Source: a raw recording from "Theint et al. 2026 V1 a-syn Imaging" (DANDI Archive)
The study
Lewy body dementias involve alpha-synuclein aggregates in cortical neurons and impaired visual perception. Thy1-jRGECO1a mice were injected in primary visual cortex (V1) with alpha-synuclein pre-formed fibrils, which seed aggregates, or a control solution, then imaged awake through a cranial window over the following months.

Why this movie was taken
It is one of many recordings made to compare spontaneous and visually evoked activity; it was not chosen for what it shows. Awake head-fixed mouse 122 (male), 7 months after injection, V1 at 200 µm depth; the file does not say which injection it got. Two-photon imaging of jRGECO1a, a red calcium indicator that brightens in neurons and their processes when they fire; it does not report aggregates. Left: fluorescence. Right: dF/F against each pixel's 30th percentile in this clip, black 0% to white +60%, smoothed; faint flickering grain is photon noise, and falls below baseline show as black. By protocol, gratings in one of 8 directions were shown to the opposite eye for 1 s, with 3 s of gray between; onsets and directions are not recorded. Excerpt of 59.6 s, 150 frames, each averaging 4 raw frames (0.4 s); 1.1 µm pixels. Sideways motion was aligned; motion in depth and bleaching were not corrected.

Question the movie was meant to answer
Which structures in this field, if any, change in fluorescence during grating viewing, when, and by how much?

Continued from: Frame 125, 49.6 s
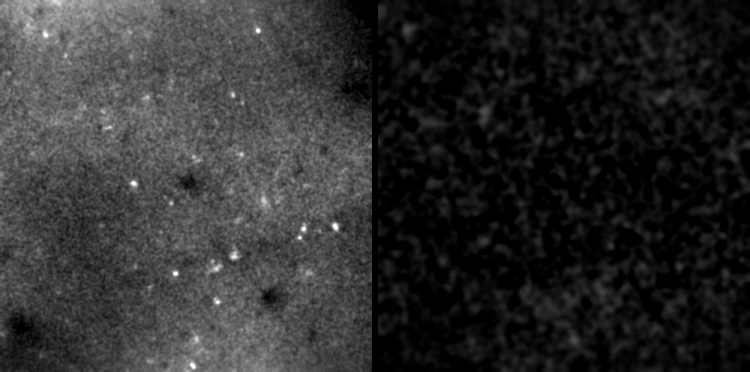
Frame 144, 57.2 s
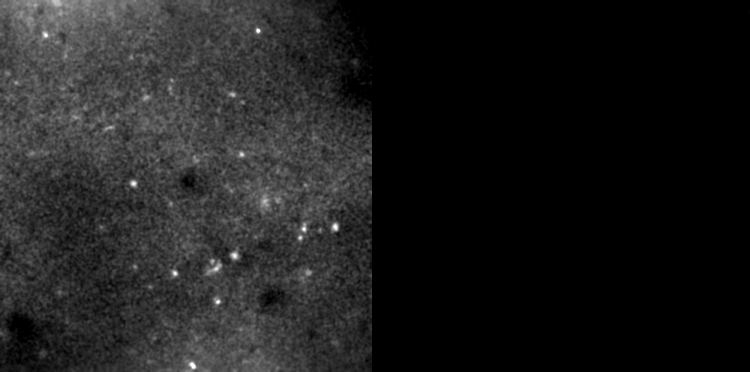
V1 neuropil goes through further seesaws of modest size, then a deep deficit. At 50.0 s the upper field is up about 10% while the lower corner is at baseline; by 51.2 s everything is 5-8% below. At 52.0-52.4 s the lower-corner processes lead the recovery, at 6-11%, while the upper field is near or below baseline. At 53.6 s most of the field is up 5-13%, strongest in the middle and lower field on one side, and one upper corner hardly changes (2%). Calcium entering regional groups of processes would produce this; movement or blood flow tied to the same cycle might.

The rise fades by 54.8 s, and at 57.2 s the field is about 14% below baseline. Bleaching cannot explain that loss, given the gain 3.6 s earlier. The steady bright profiles are down only about 4% in their own light, so simple optical dimming is unlikely too. The lower vessel's dark profile is no wider than usual. This deficit falls at mid-cycle, like those at 21.2, 29.2 and 45.2 s.

A lower-field profile, active in several earlier cycles and about 17 µm from the one that peaked at 32.0 s, reaches about 42% at 53.6 s and fades over 0.8 s. The profile seen above the edge at 2.4 and 35.6 s returns at 44% at 55.2 s.

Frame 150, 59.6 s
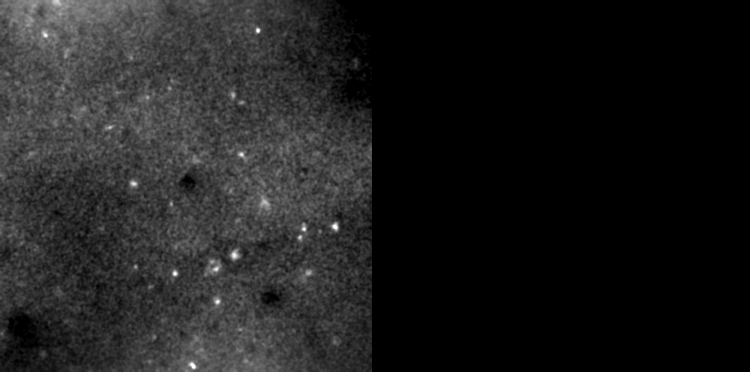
V1 neuropil recovers from one complete deficit only to enter another 2.4 s later. Its axons and dendrites return first below the oblique edge, at about 6% by 57.6 s while the rest is still below baseline, reach a weak, fairly even 5% at 58.0-58.4 s, then lose it first in the same lower corner at 58.8 s. By 59.6 s the field is about 13% below baseline. Here the steady bright profiles also lose about 7% of their own light, so movement in depth or dimming may take a larger share than in earlier deficits.

The close pair's partner rises to 28% at 58.0 s and fades to 9% by 58.4 s. A small round upper-field profile builds from 18% at 58.4 s to 36% at 58.8 s and is back at the level of its surroundings by 59.2 s. With the fast decay of this indicator, brief firing is as good an explanation as refocusing for both.

The last deficit fits the 4 s series and the one before falls half a cycle from it. Over this minute the lower corner leads the upper field in all fifteen 4 s cycles. Neuropil and a few compact profiles therefore change in step with the grating period, although which moment is the onset, and which direction was shown, cannot be read from the movie.

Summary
In V1, grating signals arriving through the thalamus make tuned neurons spike. Calcium then enters their cell bodies, dendrites and axons, and jRGECO1a brightens. In this movie the neuropil dominated. It rose broadly by about 26% at 2.4 s, and by 8-12% at 14.0, 22.4, 24.4 and 46.4 s. Gains of about 10-23% in one lower corner, behind an oblique edge, recurred once per cycle (5.6, 9.2, 13, 16.8, 20.8 s and on) and were followed by the upper field. Field-wide lows of 5-17% below baseline came at two points of the cycle: near 11.2, 15.6, 23.2, 27.2, 47.6 and 59.6 s, and half a cycle away at 21.2, 29.2, 45.2 and 57.2 s.

Two facts make these changes more likely to be partly neuronal. Signal in V1 cells of anaesthetised Thy1-jRGECO1a mice halves in 0.11-0.18 s (PMC6181368), so falls within 0.4 s do not exclude calcium; lows below a 30th-percentile baseline do not either. In the deepest lows the neuropil lost about 12% while the steady bright profiles lost about 5% of their own light, less than simple optical dimming would take. Small structural changes show that some movement in depth remains, and activity, movement and haemodynamics probably mix.

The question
Partly answered. The difference between lower and upper neuropil repeats every 4.0 s, the grating period, in all 15 cycles. The same mouse's other grating recording, 102 µm deep, shows a similar 4 s regional rhythm, and its spontaneous recording does not. Averaged over cycles, the lower corner swings by about 14% and one upper corner by about 12%, with the upper field roughly 1 s later. Two compact profiles also keep this rhythm: the close pair's partner, peaking at 30-50%, and a lower-field profile, peaking at about 40%. Others flash only in some cycles, as cells tuned to one of the eight directions might: one above the edge (2.4, 35.6, 55.2 s), another lower-field one (32.0, 36.0 s) and a round upper-field one (4.8, 24.4 s). The period links these changes to the gratings, but onsets, directions and running or pupil records are missing, so a visual response cannot be separated from movement or arousal tied to each grating. The movie cannot show an effect of alpha-synuclein.

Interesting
1. Lower and upper neuropil take turns within each cycle. This could be retinotopic input, different responses to grating onset and end, stimulus-linked movement, or blood-volume change, which also alters two-photon signals during gratings (PMC12119086). I favour a visual response, with low to moderate confidence. Stimulus times, a calcium-insensitive second fluorophore, fast volume imaging and running records would separate these.

2. Bright spots near the lower vessel form a ring around a dimmer centre at 9.2 and 59.6 s, but a different shape at 0.0 s. The ring appears with neuropil both high and low. The spots could be lysosomal indicator or lipofuscin around a nucleus, or a perivascular cell. Confidence is low for identity, and moderate that the sampled plane shifts. A z-stack, emission spectra and LAMP1, NeuN and CD206 staining would test this.

3. The close pair's partner follows the 4 s cycle while its neighbour, 13 µm away, stays constant, and it can flash against near-baseline surroundings (25.6 s). Confidence in firing is moderate. Depth-corrected imaging at the full frame rate, aligned to grating onset and direction, would test it.

